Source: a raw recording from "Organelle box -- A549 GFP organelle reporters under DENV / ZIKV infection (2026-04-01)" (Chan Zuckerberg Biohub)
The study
Live A549 human lung adenocarcinoma cells, each well carrying one GFP-tagged organelle marker (SEC61B, TOMM20, EEA1 or CLTA), were imaged in 3D on a spinning-disk confocal, uninfected or after Dengue or Zika virus was added. Each condition has two replicate wells. For EEA1 there are 17 Zika, 17 Dengue and 16 uninfected fields.

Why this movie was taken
It is one field of many, from Zika well C6, collected to follow an organelle marker over time across conditions; nobody chose it for what it shows. Left: GFP-EEA1, marking early endosomes, as a maximum projection that may not span the whole cell depth (gamma 0.7; the brightest parts can saturate). Right: label-free phase of the same field, one plane. There are only 4 frames, at 0, 6, 12 and 18 h after the first; filming began a few hours after virus was added, and the dose is not given. Scale 0.352 µm per pixel. No channel shows which cells are infected. Cells can move, divide or detach unseen between frames, and bleaching, drift and focus are not corrected. Contrast is fixed across the EEA1 movies.

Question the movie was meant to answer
In a Zika-exposed well, do the EEA1 signal and the cells' shape, number or arrangement change over 18 h, or stay the same?

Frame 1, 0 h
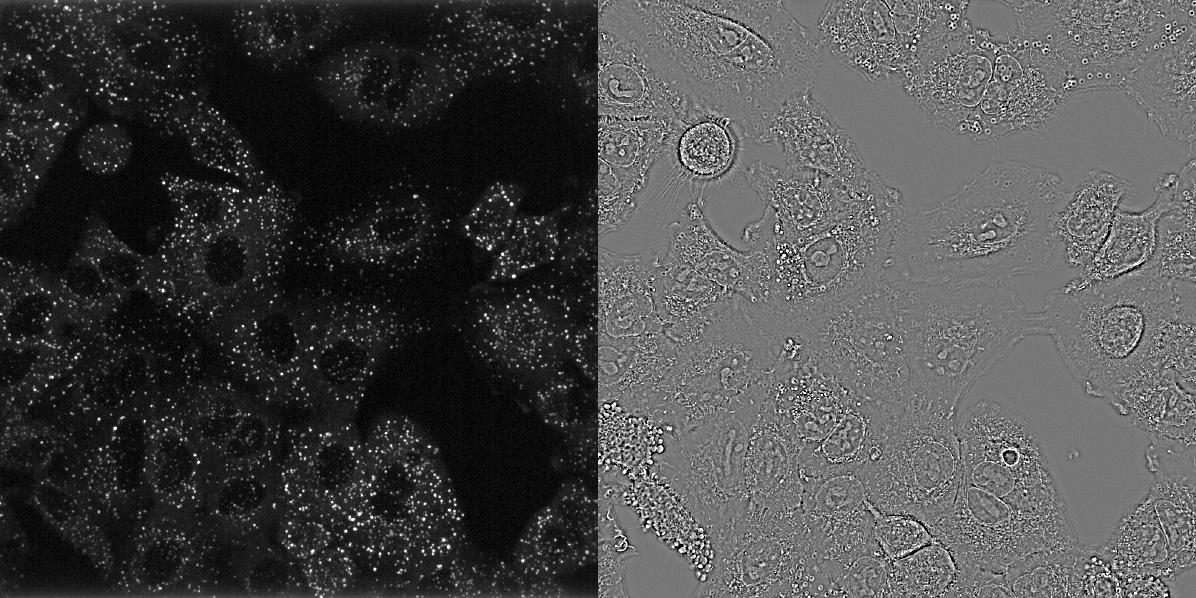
These A549 cells, an epithelial line from human lung, are sorting what they take up through early endosomes, which GFP-EEA1 marks as separate puncta, typically scores per cell and about 200 in the largest bright cell. EEA1 is known to cycle between cytosol and membrane: Rab5-GTP and the lipid PI3P recruit it to early endosomes, where it tethers vesicles for fusion [PMC12162657]. The faint haze between puncta is probably the unbound pool. In other work, in Vero cells, Zika virus enters by clathrin-mediated endocytosis, meets EEA1 endosomes within minutes and fuses from acidified late endosomes [PMC6500006]; it then replicates on ER membranes. Over 18 h the movie therefore mostly probes later effects on trafficking and cell health rather than first entry.

At this point, some hours after virus addition, most cells look healthy. They are flat and spread in an incomplete monolayer with open gaps, and they keep clear nuclei and nucleoli. Their endosomes are scattered through the cytoplasm, without one dominant perinuclear cluster, and the nuclei exclude the haze. Brightness varies between neighbours, probably reflecting expression and cell thickness; two compact cells beside the upper gap and a group beside the lower gap carry especially bright endosomes. One rounded cell held by retraction fibres could be entering mitosis or detaching. Coarsely granular, blebbed cells at two edges could be stressed, dying or simply not yet spread; similar cells are present in uninfected wells at this time. None of this identifies infected cells.

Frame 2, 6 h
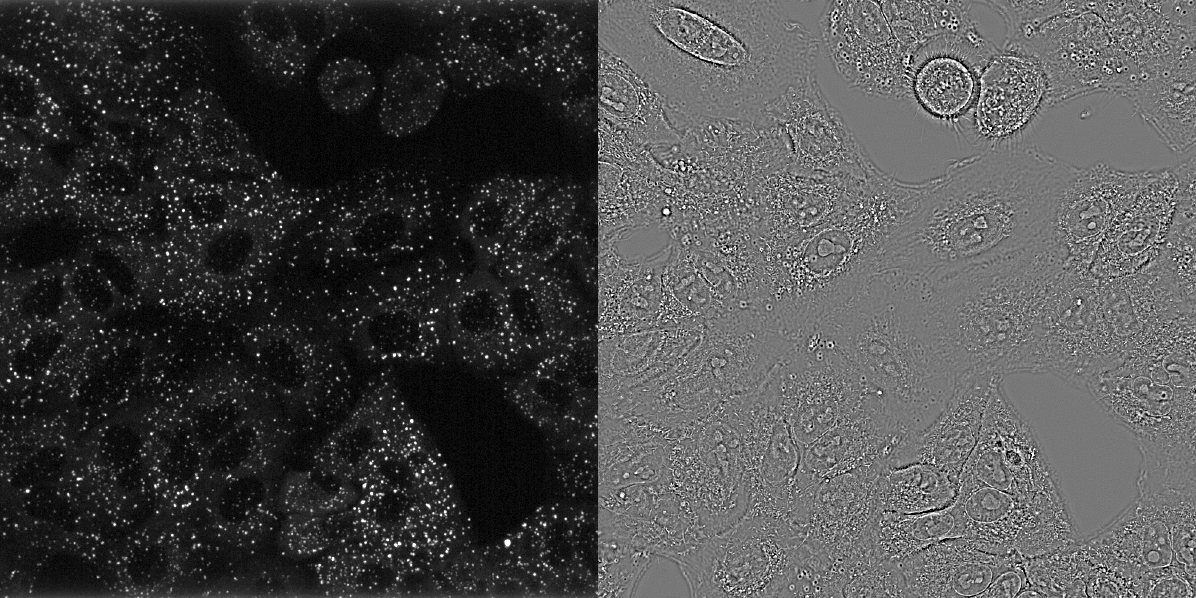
The epithelial cells are spreading and closing gaps while their early endosome system looks essentially unchanged. The space around the former rounded cell is nearly filled, a flat cell has pushed its edge up into the upper gap, and the lower gap has lost about a quarter of its area. In the middle of the field, thin cell sheets already spanned most of the space at 0 h; thicker, endosome-bearing cytoplasm now occupies them. The two compact cells beside the upper gap have flattened, so their bright, crowded endosomes are more dispersed. Puncta keep the same median brightness and nearly the same density per cell area, with no consistent swelling, clustering or loss; EEA1 recruitment therefore seems intact.

The rounded cell is no longer where it was, and flat cells occupy its place. It may have divided and respread, or detached or moved away. The most conspicuous granular cells are also gone; death is possible, but so is respreading, which a similar blebbed cell did within 6 h in an uninfected well.

At the edge of the upper gap, two rounded cells about 20 to 25 µm across now sit where a closely apposed, mirror-image pair lay flat at 0 h, so they are probably the same two cells. In one, a dark bar crosses the middle where the EEA1 haze drops by about half, as expected of chromosomes on a metaphase plate after nuclear envelope breakdown. Two neighbours rounding together suggests sister cells in near-synchronous mitosis. Nothing here separates a Zika effect from ordinary culture growth.

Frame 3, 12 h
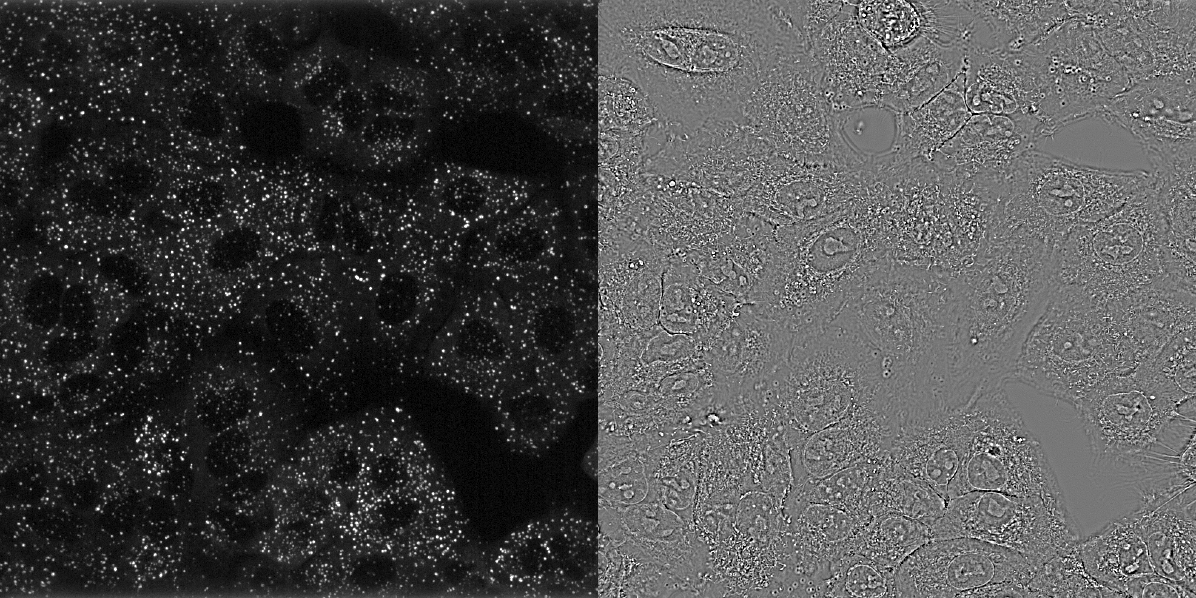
The epithelium keeps growing and closing up while its early endosomes hold the same organisation. Cells have advanced into the upper gap, leaving a nearly round hole ringed by cells and a larger, elongated opening beside it. The lower gap is still open but has lost about another third of its area, so closure proceeds on both fronts, probably driven by spreading and division.

Where the two rounded cells sat, a tight group of four small, flattened cells now meets along borders that converge near one point. Each has its own nucleus, with endosomes gathered beside it. This strongly favours the mitotic reading: both rounded cells probably divided and their four daughters respread, although untracked neighbours could in principle have moved in. The daughters' puncta are about as bright as those of the original pair at 0 h, so division seems to have left EEA1 on endosomes. A newly rounded cell with retraction fibres at the far side of the lower gap, and a compact, coarsely granular one at the top edge, may be entering mitosis or becoming sick.

Elsewhere EEA1 still labels separate, scattered puncta, with no consistent swelling, collapse around nuclei or loss to haze, so recruitment and overall endosome identity appear maintained. Continued growth argues against widespread cell death, but does not exclude infection.

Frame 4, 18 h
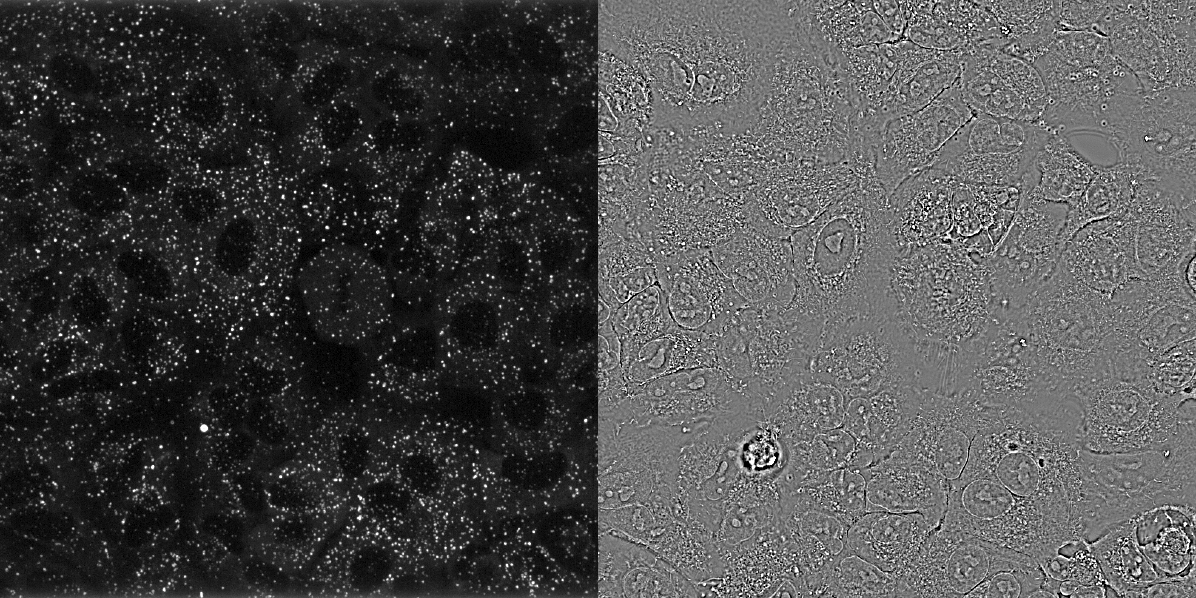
The epithelium has nearly finished closing, and one cell is caught in mitosis. Cells with dark nuclei and scattered endosomes now occupy the lower gap. The round hole has sealed, and the upper opening has shrunk to roughly a fifth of its 12 h size. Spreading, division and migration probably all contribute.

In the centre, a broad cell about 33 µm across, with retraction fibres, has EEA1 haze across its width, broken only by a dark bar about 16 µm long where the haze falls by more than half. This is probably a metaphase plate seen edge-on: chromosomes exclude the cytosolic EEA1 pool, which spread once the nuclear envelope broke down. The cell is wider and less sharply rounded than the mitotic pair at 6 h, so it may be only partly rounded or carry extra chromosomes. Its endosomes remain discrete and dispersed.

Some cells look abnormal. A granular, crumpled group just above the mitotic cell, and another at a corner of the field, enclose large clear compartments; one corner cell appears to hold a round granular body, perhaps an engulfed cell or a vacuole. A compact, refractile body among flat cells is probably a dying cell or its remnant. In other work Zika vacuolates and kills neural progenitors [PMC7697661], but crowding or ordinary death could explain these few cells.

Elsewhere early endosomes remain separate puncta. A bright two-nucleus cell near the former gap has dimmed by about a fifth since 12 h; bleaching is unlikely, because the field as a whole did not dim. Over 18 h, then, cell arrangement changed but endosome organisation did not, with no clear Zika effect; infection itself remains unknown.

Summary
Early endosomes receive and sort what A549 cells take up. In other work, Rab5-GTP and PI3P recruit EEA1 to their membranes, where it tethers vesicles for fusion [PMC12162657]. Here GFP-EEA1 labels separate puncta, typically scores per cell, scattered around dark nuclei, and this organisation persists throughout. The epithelium around them changes. At 0 h, flat cells leave wide gaps, with one rounded cell and some coarsely granular cells that may be dying or not yet spread. By 6 h, gaps have shrunk, the most granular cells are gone, and a pair of flat neighbours beside the upper gap has rounded up, one with a dark bar that is probably a metaphase plate. By 12 h, four small flattened cells occupy that site, which strongly suggests that both divided; the upper gap is down to two holes and the lower gap is smaller. By 18 h, the lower gap and round hole have closed, leaving a narrow opening. One broad cell with a dark central bar is probably in metaphase, a compact, refractile body is probably a dying cell, and two small groups of crumpled cells enclose large clear compartments. Spreading, migration and division probably drive closure together.

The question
The movie answers this partly. Cell arrangement clearly changed: open substrate fell in every interval, from more than a tenth of the field to under 1%, and cells became more crowded. Cell number probably rose, and one pair very likely became four, but untracked migration prevents an exact claim. Most cells stayed flat and adherent, with a few rounded, refractile or vacuolated exceptions. EEA1 kept its scattered punctate pattern in all four frames. Puncta kept nearly the same brightness and size, while their density rose modestly, from about 69 to 81 per 1,000 µm² of cell-covered area. Three uninfected fields from two wells also closed gaps and showed small rises (68 to 83, 74 to 83 and 64 to 69), so neither change points to Zika. No widespread cell death appeared. That does not exclude infection: in other work with A549 cells, Zika damage came later at lower dose and separated most clearly from controls about three days after infection [PMC9431523]. Whether Zika had a subtle effect remains unanswered, because infection is unmarked and the comparison covers few fields.

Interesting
1. The pair rounded at 6 h carries fainter, finer EEA1 puncta than many flat neighbours, yet the flat pair at that site at 0 h and the four probable daughters at 12 h have similarly faint puncta. The faintness is therefore probably a property of these cells, such as low expression, rather than EEA1 leaving endosomes in mitosis. Puncta per cell area did not fall in rounded cells. Confidence is moderate, since lineage was not tracked. Full-depth imaging every few minutes with a chromosome marker would test this.

2. A cell beside the lower gap carries a conspicuous round inclusion, about 6 µm across, near its nucleus at 0 h. At 6 h it is less regular with a smaller dark body beside it, at 12 h a small dark body remains, and at 18 h two small ones flank the nucleus. EEA1 is low inside it at 0 h, so it is probably not a swollen early endosome. It could be a shrinking vacuole, a lipid body or engulfed debris; a similar inclusion occurs in an uninfected cell. Confidence that these are one structure or its fragments is moderate. Frequent imaging with LAMP1 and lipid dyes would help.

3. The group with the brightest endosomes stands out from 0 to 12 h, then less at 18 h, mainly because a two-nucleus cell in it dims by about a fifth. The whole field does not dim, which argues against bleaching, and this cell keeps two nuclei in every frame, so dilution by its own division is unsupported. Spreading or changed expression is possible. Confidence is low. Cell tracking and staining for endogenous EEA1 and viral antigen would help.

4. The clear compartments in crumpled cells at 18 h could be vacuoles, engulfed cells or fluid trapped between compacted cells. In other work Zika vacuolates neural progenitors [PMC7697661], but a link here is a guess with low confidence. A membrane dye with viral antigen staining, scored blind in infected and uninfected wells, would test it.

